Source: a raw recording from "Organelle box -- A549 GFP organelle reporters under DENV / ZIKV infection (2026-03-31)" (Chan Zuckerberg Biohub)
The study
Live A549 human lung adenocarcinoma cells, each well carrying one GFP-tagged organelle marker (SEC61B, TOMM20, EEA1, PEX3, CLTA or RAB11A), were imaged in 3D every 6 h on a spinning-disk confocal, in two uninfected wells, a dengue-infected well and a Zika-infected well per marker. For PEX3 the record lists 9 dengue fields (well C4) and 17 uninfected fields (wells A4, B4).

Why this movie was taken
It is one field of the dengue well C4, part of a systematic collection and not chosen for what it shows. Left panel: GFP-PEX3, marking peroxisomes, as a maximum projection that may not span the whole cell depth (gamma 0.7, fixed contrast, brightest parts can saturate). Right panel: label-free phase of the same field, one plane, reconstructed from brightfield. Scale 0.352 µm per pixel. There are only 4 frames, at 0, 6, 12 and 18 h after the first; filming began a few hours after virus was added (exact delay and dose not given). No channel reports which cells are infected. Cells can move, divide or detach unseen between frames; bleaching, drift and focus are uncorrected. Fields of one well may overlap and are not independent replicates.

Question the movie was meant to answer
In a dengue-exposed well, do the amount, brightness or distribution of peroxisomes, or the shape and number of cells, change over 18 h, and does any change differ from uninfected wells?

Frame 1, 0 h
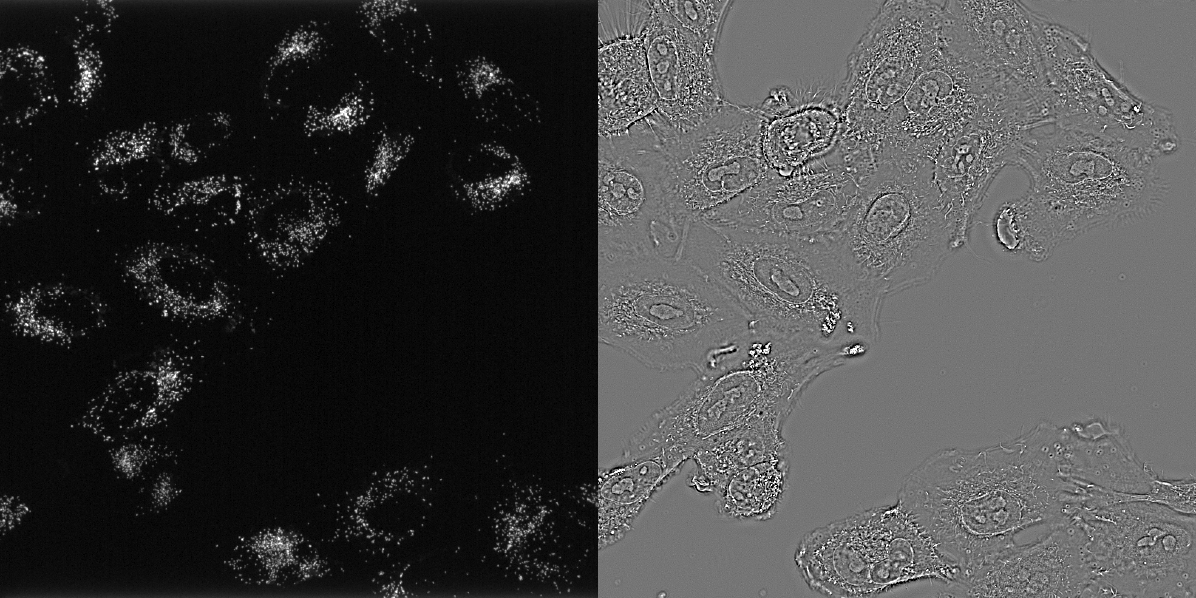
A549 lung epithelial cells carry their peroxisomes as many small, separate organelles that move along microtubules, oxidise very-long-chain fatty acids, make ether-lipid precursors and break down hydrogen peroxide. PEX3 sits in the peroxisomal membrane and docks PEX19, which delivers new membrane proteins, so GFP-PEX3 reports where peroxisomal membrane is, not how active it is. Peroxisomes also carry MAVS, an adaptor for sensing viral RNA. Dengue replicates on ER membranes. In other work infected cells lost peroxisomes, and the capsid binds PEX19, but a Zika capsid mutant that cannot bind PEX19 still reduced peroxisomes in A549 cells, so the mechanism is unsettled (PMC8874546). This series asks whether anything similar appears here over 18 h.

At this point the peroxisome population looks abundant and mostly punctate: most cells hold many discrete dots that leave the nucleus empty and often crowd to one side of it, probably near the microtubule-organising centre, with sparser dots further out. Brightness, density and even dot size differ between cells, which could reflect reporter expression or cell thickness as easily as infection. Most cells are well spread in islands with open edges, with clear nuclei and nucleoli. A few are compact, including one thick cell in the upper island held by retraction fibres, which could be entering or leaving mitosis or poorly attached; refractile debris clumps lie on spread cells near that island's edge. Virus was added hours earlier, so this is an early reference rather than an uninfected baseline, and infected cells cannot be identified.

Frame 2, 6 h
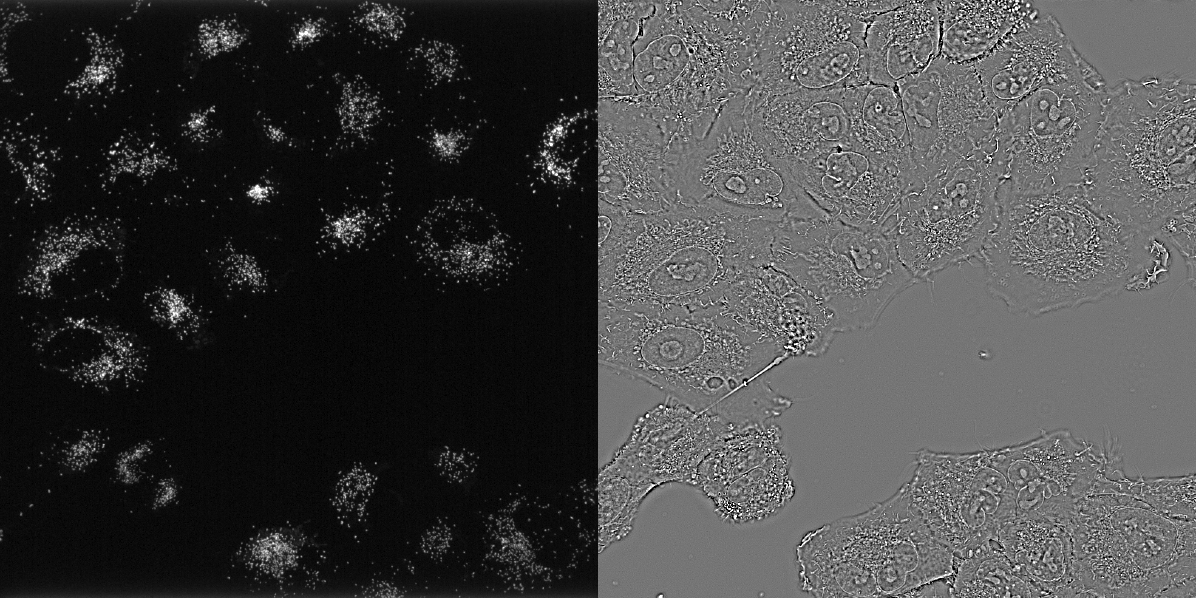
The upper island has become more crowded and its cells now hold smaller groups of peroxisomes, but the population has not collapsed. More, smaller cells sit close together there, and cells fill the notch that was open along the island's edge; the field goes from roughly 25 to 33 visible nuclei. Neighbouring small cells in both islands, some where one large cell lay before, suggest division, although migration into the field could also contribute and no mitosis was caught.

Several cells now carry a compact cluster beside the nucleus, one of them very tight, while others keep a wide crescent or ring of separate dots; the cells have rearranged too much to say that a given crescent became a given cluster. Total PEX3 signal rises slightly, and the area that half of it occupies rises with it, so peroxisomes are not packed tighter on average. Sharing the organelles among more cells could therefore explain most of the smaller groups, with dynein-driven gathering near the centrosome probably adding to the few tight ones. Dengue remodelling is also possible, but nothing here singles it out. Clusters look bright partly because dots overlap in projection. Nuclei and nucleoli remain clear, with no widespread rounding or detachment, so there is little sign of cell killing yet.

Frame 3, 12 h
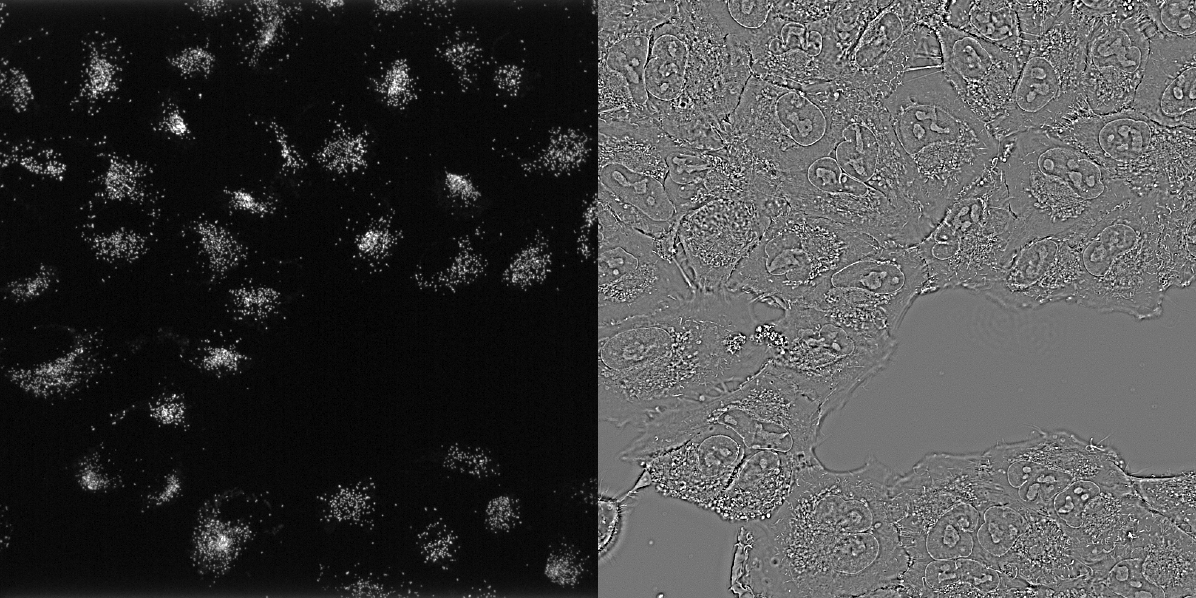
The cells keep multiplying and spreading, and their peroxisomes are shared among more, mostly smaller cells rather than visibly lost. Where one large cell carried a ring of peroxisomes along the upper island's edge, two neighbouring smaller cells now each hold their own group, consistent with division though no mitosis was caught. The lower island has spread sideways to meet the compact granular cells, joining the islands and narrowing the gap, so adhesion and migration look intact.

PEX3 still marks separate dots in nearly every cell, without an obvious shift to a diffuse pool. A few tight clusters beside nuclei remain, and one appears slightly looser and more elongated than at 6 h, if it is the same cell, which suggests reversible positioning along microtubules. Crowding and division probably explain most of this; any dengue effect needs the uninfected fields. One cell at the margin is rounded, which could mean mitosis or detachment, while most nuclei and nucleoli remain clear.

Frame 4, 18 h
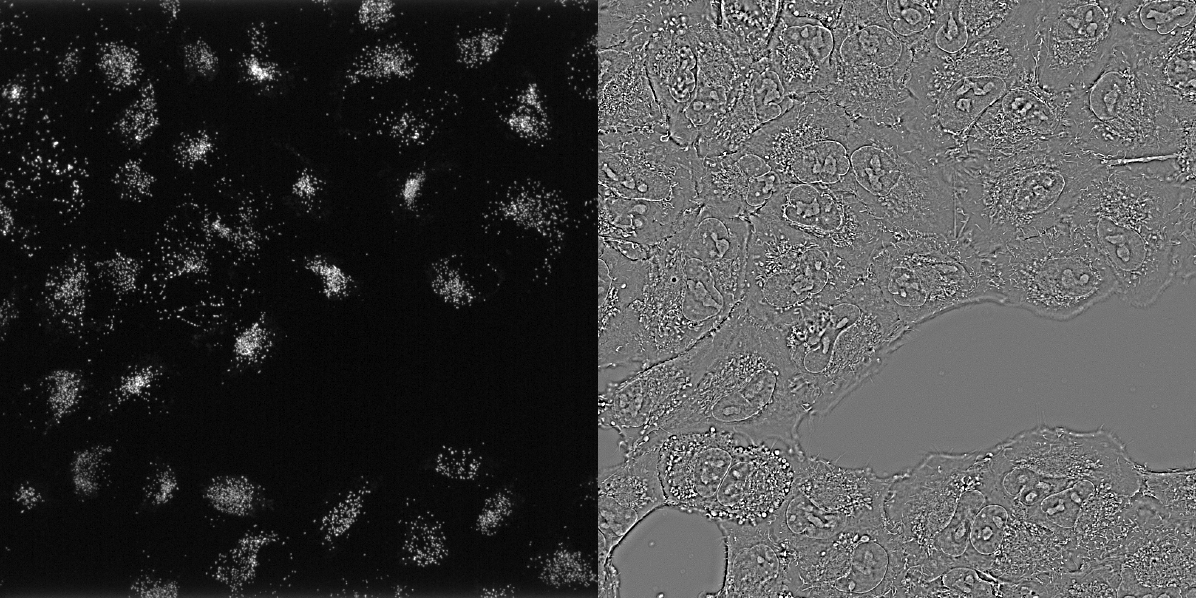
The peroxisomes remain punctate and abundant, but a few cells now stand out. In the left part of the upper island, one or two cells spread sparse dots far into the periphery, some in short rows, probably strung along microtubules. At the edge of the field, inside the confluent sheet, another cell carries scattered, coarser and brighter dots, which could be clustered or enlarged peroxisomes, reduced fission, or more reporter per organelle. A cell with a similar nucleus lay in about the same place at 12 h with its dots more gathered, so it may be the same cell dispersing its peroxisomes. Neither pattern is a dengue signature: some cells here already had coarse dots at 0 h, and uninfected fields contain cells with coarse or widely scattered dots too. Other cells keep compact perinuclear clusters or ordinary dispersed dots, and no widespread diffuse PEX3 pool appears.

In the lower island, the pair of nuclei that shared one peroxisome group at its left end have moved apart, each now with its own group. Either two overlapping cells separated or a two-nucleus cell completed its separation, so the organelles end up shared out. The main gap has almost stopped closing, while the small lower-left opening has lost roughly 40% of its area, keeping a smooth, concave border that suggests tension. The rounded cell there is gone; whether it spread, moved or detached is unseen. Nuclei and nucleoli remain clear, so widespread killing is not evident by 18 h.

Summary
A549 cells distribute peroxisomes along microtubules and share them between daughters at division, while import and fission rebuild the pool. GFP-PEX3 reports where peroxisomal membrane lies, not its metabolic or antiviral activity. At 0 h, large, well-spread cells mostly hold wide crescents or rings of separate peroxisomes around a dark nucleus. By 6 h the upper island is more crowded and several cells carry compact juxtanuclear clusters. By 12 h more, mostly smaller cells each carry their own group, and the lower island has spread to meet the granular cells; most of the gap closure falls before this time. By 18 h the main gap is nearly unchanged. Most cells keep punctate PEX3, but one or two disperse it sparsely and one carries coarser, brighter dots. Visible nuclei rise from roughly 25 to 45, probably mainly by division, with migration contributing; no mitosis was clearly caught. Nuclei and nucleoli stay clear, and there is no widespread cell loss.

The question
The movie answers this partly. Cells become more numerous and smaller, clearest between 0 and 12 h, and the covered area rises from about two thirds to 86% of the field. Detected dots rise only about 20%, so each cell holds fewer peroxisomes in a smaller territory. Average packing hardly changes, so the compact groups mostly reflect sharing among more cells; crowded dots are undercounted. Isolated dots dim about 10%, within the spread of uninfected fields, and PEX3 remains punctate.

Three uninfected fields (two wells) show the same crowding and smaller groups, and no obvious dengue-specific pattern stands out. Dot signal per covered area fell about 8-14% over 18 h in this and two other dengue fields, against a fall of 3-7% in the B4 field and a rise of at least 11% in the two A4 fields. This hints that PEX3 kept pace with growth less well in the dengue well, but the uninfected wells differ as much from each other, confluence and bleaching contribute, and there is one dengue well. Infected cells are unmarked, and later effects could be missed.

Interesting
1. At 18 h one cell at the edge of the field, inside the upper sheet, carries scattered, coarser, brighter PEX3 dots. Reduced fission, clustering or high reporter expression could explain it. Similar cells appear here at 0 h and in an uninfected well, so natural variation in expression or organelle size is likelier than infection. Super-resolution imaging with PMP70, catalase and DRP1 staining, plus dengue NS3 or E, would separate these.

2. Nearby, one or two cells scatter sparse peroxisomes widely, some in short rows, while neighbours keep tight clusters. This could reflect different motor balance or microtubule organisation; the contrast is convincing, the mechanism a guess, and widely scattered peroxisomes also occur without virus. Fast imaging with labelled microtubules, with and without dynein inhibition, would test it.

3. Compact, granular cells at the lower left seem to persist from 0 to 18 h with only modest PEX3 groups, and round granules line their rim by 18 h, so the granules are probably mostly not peroxisomes. Similar granular cells sit at island edges in uninfected wells, so infection is not needed. Lipid droplets, lysosomes or lamellar bodies are candidates. Confidence is moderate, since identity across 6 h gaps is inferred. BODIPY, LysoTracker and ABCA3 labelling with denser tracking would help.

